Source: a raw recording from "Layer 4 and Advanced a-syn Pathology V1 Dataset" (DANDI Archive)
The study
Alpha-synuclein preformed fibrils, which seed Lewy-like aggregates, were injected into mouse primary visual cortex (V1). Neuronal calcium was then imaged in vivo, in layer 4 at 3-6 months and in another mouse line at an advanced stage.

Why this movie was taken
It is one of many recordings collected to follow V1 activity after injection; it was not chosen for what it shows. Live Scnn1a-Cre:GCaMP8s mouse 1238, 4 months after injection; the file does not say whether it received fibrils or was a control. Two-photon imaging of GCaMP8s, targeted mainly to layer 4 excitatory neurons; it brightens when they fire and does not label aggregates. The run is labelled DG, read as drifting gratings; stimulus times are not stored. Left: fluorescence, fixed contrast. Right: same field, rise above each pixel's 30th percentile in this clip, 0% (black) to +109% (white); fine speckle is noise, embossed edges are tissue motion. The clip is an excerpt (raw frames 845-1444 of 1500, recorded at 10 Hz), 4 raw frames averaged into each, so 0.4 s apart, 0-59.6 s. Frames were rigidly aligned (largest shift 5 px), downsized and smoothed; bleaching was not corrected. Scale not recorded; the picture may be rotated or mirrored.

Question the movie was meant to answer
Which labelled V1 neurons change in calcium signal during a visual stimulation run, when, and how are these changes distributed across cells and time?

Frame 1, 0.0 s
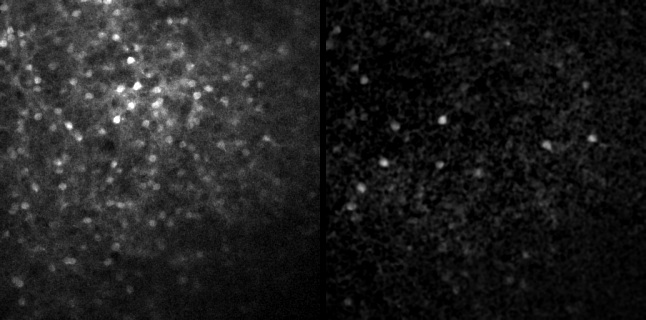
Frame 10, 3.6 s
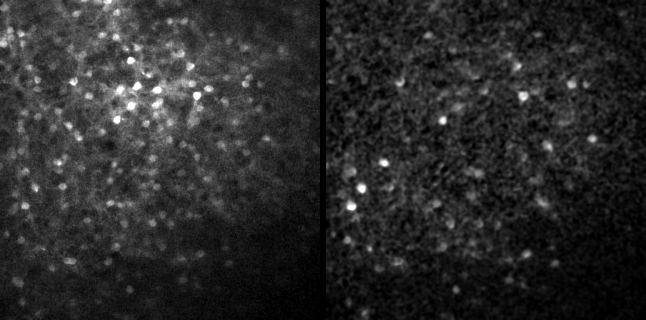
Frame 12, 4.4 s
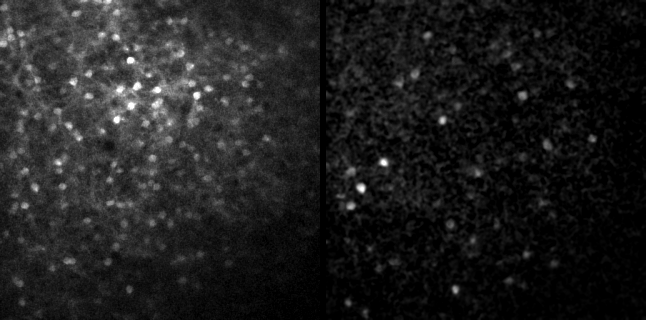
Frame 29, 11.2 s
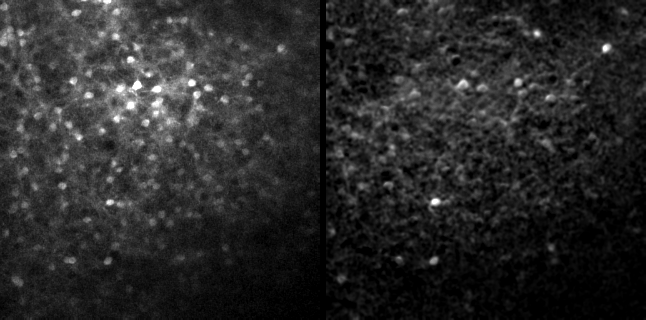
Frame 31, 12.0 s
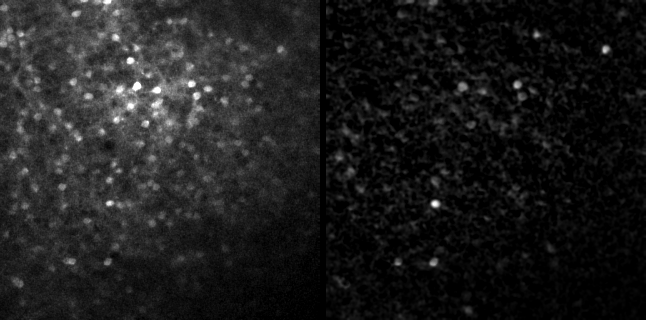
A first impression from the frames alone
The opening ensemble seems to return about 48 s later, as if a roughly 12-step stimulus cycle had restarted. Seen: many somata active at 0-7 s are active again at about 45-60 s, at matching positions in the sheets, and most look quiet in the frames between about 10 and 38 s. The lower-edge cell is raised at 0-4.8 s and from about 46 s. Its neighbour just above is raised at 3.2-4.4 s and again at 51.6 and 59.6 s. The third soma of the row is raised at 6.8 s and at 54.0-56.0 s. The cell above the far-side neuron is raised at 3.6 and 51.6 s. A soma far below is raised at 4.4-4.8 s and 49.2 s. The side-trio cell is raised at 0-6.8 s and at 47.6 and 56-59.6 s. Several of these pairs lie near 48 s apart, which is twelve of the 4 s beats already noted. Established: gratings are often shown as a repeated set of directions, and tuned cells then return with their direction. Inference: a roughly 48 s cycle, perhaps twelve 4 s presentations in a fixed order, would explain both the changing ensembles and their return, and would recover stimulus identity that was not stored. The match is incomplete: the edge neuron that dominates at 35-54 s is not evident at the start, and the strong 11-16 s cell is not evident at 59.6 s. A slow return to the opening focal plane or arousal state could give the same pattern.

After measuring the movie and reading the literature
Early-active cells return, but no 48-second cycle shown
In one minute of mouse visual cortex imaging, six of eight named cells active at the start brighten again near the end, but their return times are scattered and early-active cells are not significantly more likely than others to be active then (38 of 69 against 40 of 85), so a repeating 48-second stimulus sequence is not shown.

Layer 4 neurons respond to gratings according to direction, so a repeated direction should recall much the same cells. The first reader saw opening cells return late and proposed that a 48 s cycle had restarted. What would settle this cannot be run here: the full 1500 frames, the stimulus log, and pupil, running or depth records are absent, and a 60 s excerpt gives only one 11.6 s overlap at that lag.

The return is partly seen. Six of eight named somata are active early and again late, but their timing is loose. Peak lags run from 43.6 to 56 s, and among all 38 cells active in both periods 4 fall near 48 s where chance predicts 3.9. The choice of cells flatters the pattern: 38 of 69 early-active cells are active late, but so are 40 of 85 others (p=0.34). Among cells quiet in the middle it is 17 of 27 against 20 of 27.

A 4 s pace is present in 6 of 6 movies. A twelve-step order is not shown. After slow drift is filtered out, the 48 s contrast is zero, and planted half-reliable repeats show that this test would have caught 20% of cells repeating, but not 10%. One measurement goes the other way: onset-aligned trials give +0.16 at gap 12, from two trial pairs (p=0.021 uncorrected, 0.055 after allowing for phase). It changes sign with the trial boundary. None of five other movies shows it. A minor repeat therefore remains possible, at about 10%.

I favour slow co-variation plus base rate. Similarity to earlier activity falls to -0.35 at 24-28 s lag and recovers to about zero, flat from 44 s; a cycle predicts a peak. Pixels away from cells follow the same course, and their similarity matrix matches this movie's cells (0.91) far better than other movies' cells (0.10-0.36). The cause is untested: image and cells covary in all six movies, so focus, arousal and out-of-focus activity are not separated. My earlier evidence that regressing image measures removes the return is withdrawn, since unrelated smooth regressors do it too.

Processing: four-frame averaging and 8-bit contrast should not create a 48 s lag, and the right panel's baseline was not used. Excerpting and residual focus change could produce an apparent return.

A 20 s bump in 3 of 6 movies is unresolved. The nearest opened paper, PMC9481246, already shows behavioural state contributing to similarity between repeats; PMC7318612 shows axial motion altering apparent activity. Nothing biological is left as new. No source paper was found.

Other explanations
(a) Fixed 48 s order of twelve 4 s presentations: about 10%. For: six of eight cells return, two of eight at 47.6 s; gap-12 trial correlation +0.16 (p=0.021 uncorrected, phase-maximised p=0.055). Against: the sign depends on trial boundary (-0.24 to +0.25); contrast 0.000; a mean-subtracted version gave p=0.38; an onset-slope version gave -0.01, p=0.22; 4 of 38 lags near 48 s; 0 of 5 other movies.

(b) Axial focus drift and return: possible part. For: static template gain is lowest in one 4 s bin, 32-36 s (0.88, against 1.07 at the start and 1.06 at 44-48 s), when many traces also dip. Against: sharp single-cell transients are not defocus, the gain is already 0.96 in neighbouring bins, and no z reference exists.

(c) Arousal or behavioural state: possible part. Slow PC1 holds 41% of slow variance, with mixed signs across cells. Untested, no pupil or running.

(d) Randomised order with chance overlap of ensembles: compatible with everything measured; no trial pair in this movie clearly beat a per-cell trial-order null (best 0.18 against 95th percentile 0.17 and 99th 0.21).

(e) Another repeat length: 20 s (gap 5) gave z about 3 in 3 of 6 movies and two of these, rec_16239105 and rec_16239388, share a gap profile (r=0.96). Against: other summary p=0.09-0.61, no aligned trial matrices for that pair (p=0.13-0.14), same bump in cell-shift nulls. Some other pairs aligned at p<0.05, one of them r=0.58, without a consistent offset. Unresolved; absent in this movie.

(f) Selection by eye of matching bright cells: contributes, since 47% of cells not active early are active late.

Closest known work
Nearest: PMC9481246 (opened, passages): behavioural state contributes independently to visual cortical population similarity between repeats. Same: similarity across time that can pass for stimulus identity. Differs: Neuropixels recordings, known stimuli, blocks over an hour apart, measured pupil and running. Left as new here: nothing of biological substance.

PMC7318612 (opened, passages): axial motion in awake two-photon V1 changes apparent activity. Same: single-plane confound, gratings shown. Differs: synaptic ROIs, vessel reference channel, correction possible.

PMC8643497 (opened, passages): a-syn PFF mice show stronger whisking-related cortical activity. Same: PFF and two-photon. Differs: striatal seeding, somatosensory cortex, no grating cycle.

PMC8397766 (not opened, abstract opening): grating responses stable across sessions; only the expectation that a repeated grating recalls its cells.

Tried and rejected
- Circular-shift null for raw lag profiles: wrap-around inflates long lags; replaced by permuted 4 s blocks.
- Subtracting each cell's 4 s-locked mean: makes dips at multiples of 4 s and accompanies rises near 54 s; those features are not interpreted.
- Regressing image components out of cells as evidence for a focal or state cause: withdrawn, because regressors from other movies and random smooth ones do the same.
- The plain Mantel permutation p in a check ignores temporal autocorrelation; replaced by cross-movie and gap-detrended controls.
- Matching this field to rec_16239048 to test a run-locked order: field match 0.11, below a different mouse (0.156), so not usable.
- A 13-beat (52 s) cycle suggested by gaps 5, 8, 13: weak or absent in this movie and rec_16239318, mirror symmetry inconsistent.
- First extraction script failed on a library argument.

